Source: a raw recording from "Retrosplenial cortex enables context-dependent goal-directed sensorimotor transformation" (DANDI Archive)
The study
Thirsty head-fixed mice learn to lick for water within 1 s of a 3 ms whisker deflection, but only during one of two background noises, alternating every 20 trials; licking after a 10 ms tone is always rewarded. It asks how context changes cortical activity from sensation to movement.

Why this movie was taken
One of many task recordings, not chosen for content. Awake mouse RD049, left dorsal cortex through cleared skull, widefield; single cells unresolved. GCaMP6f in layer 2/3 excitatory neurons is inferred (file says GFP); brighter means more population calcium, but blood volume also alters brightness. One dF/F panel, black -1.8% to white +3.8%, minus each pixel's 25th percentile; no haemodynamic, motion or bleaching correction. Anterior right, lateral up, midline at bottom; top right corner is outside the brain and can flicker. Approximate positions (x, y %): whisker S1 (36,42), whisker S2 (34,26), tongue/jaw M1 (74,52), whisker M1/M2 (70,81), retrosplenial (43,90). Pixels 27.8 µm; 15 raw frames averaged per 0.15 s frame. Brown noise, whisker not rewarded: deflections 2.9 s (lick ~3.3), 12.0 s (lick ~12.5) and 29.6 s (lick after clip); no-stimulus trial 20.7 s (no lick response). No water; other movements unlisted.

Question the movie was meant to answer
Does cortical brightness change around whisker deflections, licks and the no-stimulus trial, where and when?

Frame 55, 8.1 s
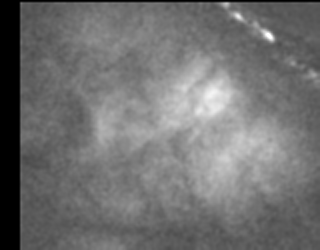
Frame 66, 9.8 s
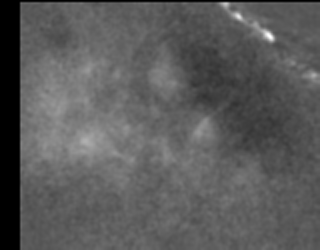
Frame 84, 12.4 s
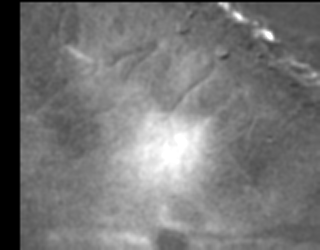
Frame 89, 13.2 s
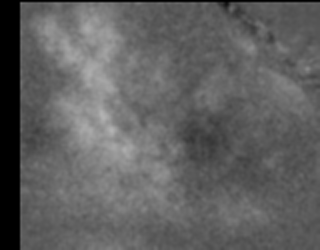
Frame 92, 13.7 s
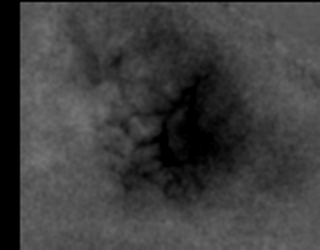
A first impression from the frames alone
The orofacial and frontal foci appear to shift together, as if matching points of two maps were paired. The notes report co-activation of two areas, but the foci are not fixed. When the sensory focus sits far back (7.7 and 22.1 s), the frontal focus lies posteromedially, toward whisker M1/M2. When the sensory focus is farther forward or has an added anterior spot (10.2, 18.8, 24.1 s), the frontal focus lies farther anterior and lateral, near ALM. The bursts at 14.4 and 15.6 s fall between. This suggests topographic sensory-motor channels, perhaps whisker pad, lip and jaw, rather than one coupled pair. Positions are read by eye from the contact sheets and the bursts are few; 26.6 s is broader and fits less well. Matched somatotopy between sensory and motor cortex is known from other work. Spontaneous, burst-by-burst selection of matched points is the inference here.

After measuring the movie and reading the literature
Touch and movement map hotspots shift together
In one 30-second recording of one mouse, across 23 bursts of brain activity, when the bright spot in the face-touch area sat farther forward its partner spot in frontal movement cortex also tended to sit farther forward and outward; the same mouse's second recording gave partial support and other mice did not show it reliably.

Tests that failed or could not be run come first. The position relation is robust in no other movie: over 24 detector settings it is positive and significant in 9 for the second recording of this mouse, 1 for RD039, 6 for RD056, 9 for RD054 and 0 for GFP. Face-video regression, blood correction and frames faster than 0.15 s were not available, so body part and cause are untested.

What is seen is clear in this one movie. Between licks, brief bursts light one spot in face somatosensory cortex and one in frontal motor cortex. With the sensory spot far back (7.8, 22.05 s) the frontal spot lies posteromedially; with it forward (10.35, 18.75, 24.15 s) the frontal spot lies farther forward and lateral. In 23 blindly detected bursts the positions correlate at r=0.83, in 23 of 24 settings. Removing the frames that suggested the idea, and their neighbours, lowers this to r=0.56 (p=0.031, n=16), so part of the strength came from the named bursts.

The same mouse's second recording repeats it at the default setting (r=0.57, n=22), but not after removing a strip of tissue between the areas (r=0.22). Its firmer repeat is the posterior sensory-frontal pair: two islands separated by uncoupled cortex, in 2 of 2 recordings of this mouse and absent in GFP, which light spread cannot easily make. The anterior pair is joined by a bright ridge and is weak evidence.

Could processing make it? Averaging 15 raw frames blurs fast movement and can merge a sweep into an intermediate spot; it should not create a matched shift in two separate places. Subtracting each pixel's 25th percentile is constant in time. Dropping black-clipped frames leaves r=0.80. Uncorrected blood signal remains possible: a general pattern-prediction test is positive in GFP too. A 30 s excerpt cannot show how common this is.

Pairing is therefore supported for RD049 and unproven for other mice. Discrete channels are not shown. In main, 7 of 8 runs with a clear sensory shift have a frontal shift of the same sign, but 1 of 4 in its second recording; a graded map, a wave, or a mixture of movement patterns all remain.

The nearest paper opened, PMC11469677, already shows sensory-to-motor topography by tracing and stimulation; the source paper gives only average seed correlations in the passages read. What is left as new is the burst-by-burst pairing in orofacial cortex, in one mouse.

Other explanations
1. Coupled wave or continuous map rather than discrete channels. For: 7 of 8 runs in main move in the same direction. Against: 1 of 4 in the second RD049 recording, and other movies mixed (3/7, 3/4, 4/6; GFP 2/5). About 40% as the better description of main.
2. Mixture of two or three movement-related patterns, each with fixed patches. For: relation is weaker within each half of the positions (0.43, 0.57). Not separated from a graded map; face video is needed. About 45% as the better description.
3. Light spread or a continuous ridge between adjacent areas. For: anterior pair prominence 0.02; ridge removal lowers main to 0.55 and removes the relation in the second RD049 recording. Against: posterior frontal island (prominence 0.73 and 0.51; GFP 0.02). About 20% as the main cause of the position regression.
4. Blood volume or vessels. For: GFP has generic coupling and a positive difference index before high-pass (0.31, p=0.023). Against: no positive position relation in GFP in 0 of 24 settings and no interaction. About 10%; one GFP mouse only.
5. Brain motion: different displacement directions, baseline motion index. Under 2%.

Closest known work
Nearest: PMC11469677 (opened, passages): tracing and optogenetic stimulation with widefield imaging show that more lateral sites in whisker somatosensory cortex map to more anterior motor cortex (L2/3 r=0.89), a mirror-reflected map; it cites Ferezou 2007 and Mao 2011 for whisker somatotopy in frontal cortex. Same: matched topography, awake widefield imaging. Left as new: burst-by-burst pairing in unstimulated orofacial cortex, so far in one mouse.
PMC5328594 (opened, passages): spontaneous GCaMP motifs follow regional axonal projections, citing Mohajerani 2013 and Vanni & Murphy 2014. Same: spontaneous S1-motor coupling. Differs: no paired-position regression in the passages read.
PMC13313688 (opened): source paper, average seed correlations.
PMC5550430 (not opened, abstract): V1 seizures spread to retinotopically matching sites; same principle, other system.
Lead from memory, not found by the searches: sensory-motor mirrored travelling or spiral waves; it could fully anticipate this.

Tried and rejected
Whole-ROI correlation: high everywhere including GFP (0.79-0.98). Seed maps: anterior seeds peak at the ROI edge. Seed-sweep slope: not significant in main (p=0.48 and 0.10); the null ignores amplitude, so inconclusive, but it does not support the claim. First detector: n=13, Sx-Fx r=0.74, p=0.002, but Sx-Fy not significant (p=0.28); second RD049 recording r=0.27, p=0.47. S-minus-F difference index: positive in GFP (0.31, p=0.023), replaced by local tests. Fixed-spot local test failed in RD039 and RD054 with negative interactions (-0.22, -0.31). Pattern prediction: positive in all movies including GFP, and the model trained on main also transfers to GFP (r=0.20), so not specific. GFP after ridge removal gave a negative relation (-0.57, p=0.026), so ridge removal can itself bias positions. Full-resolution robustness grid returned nothing; repeated at half resolution.

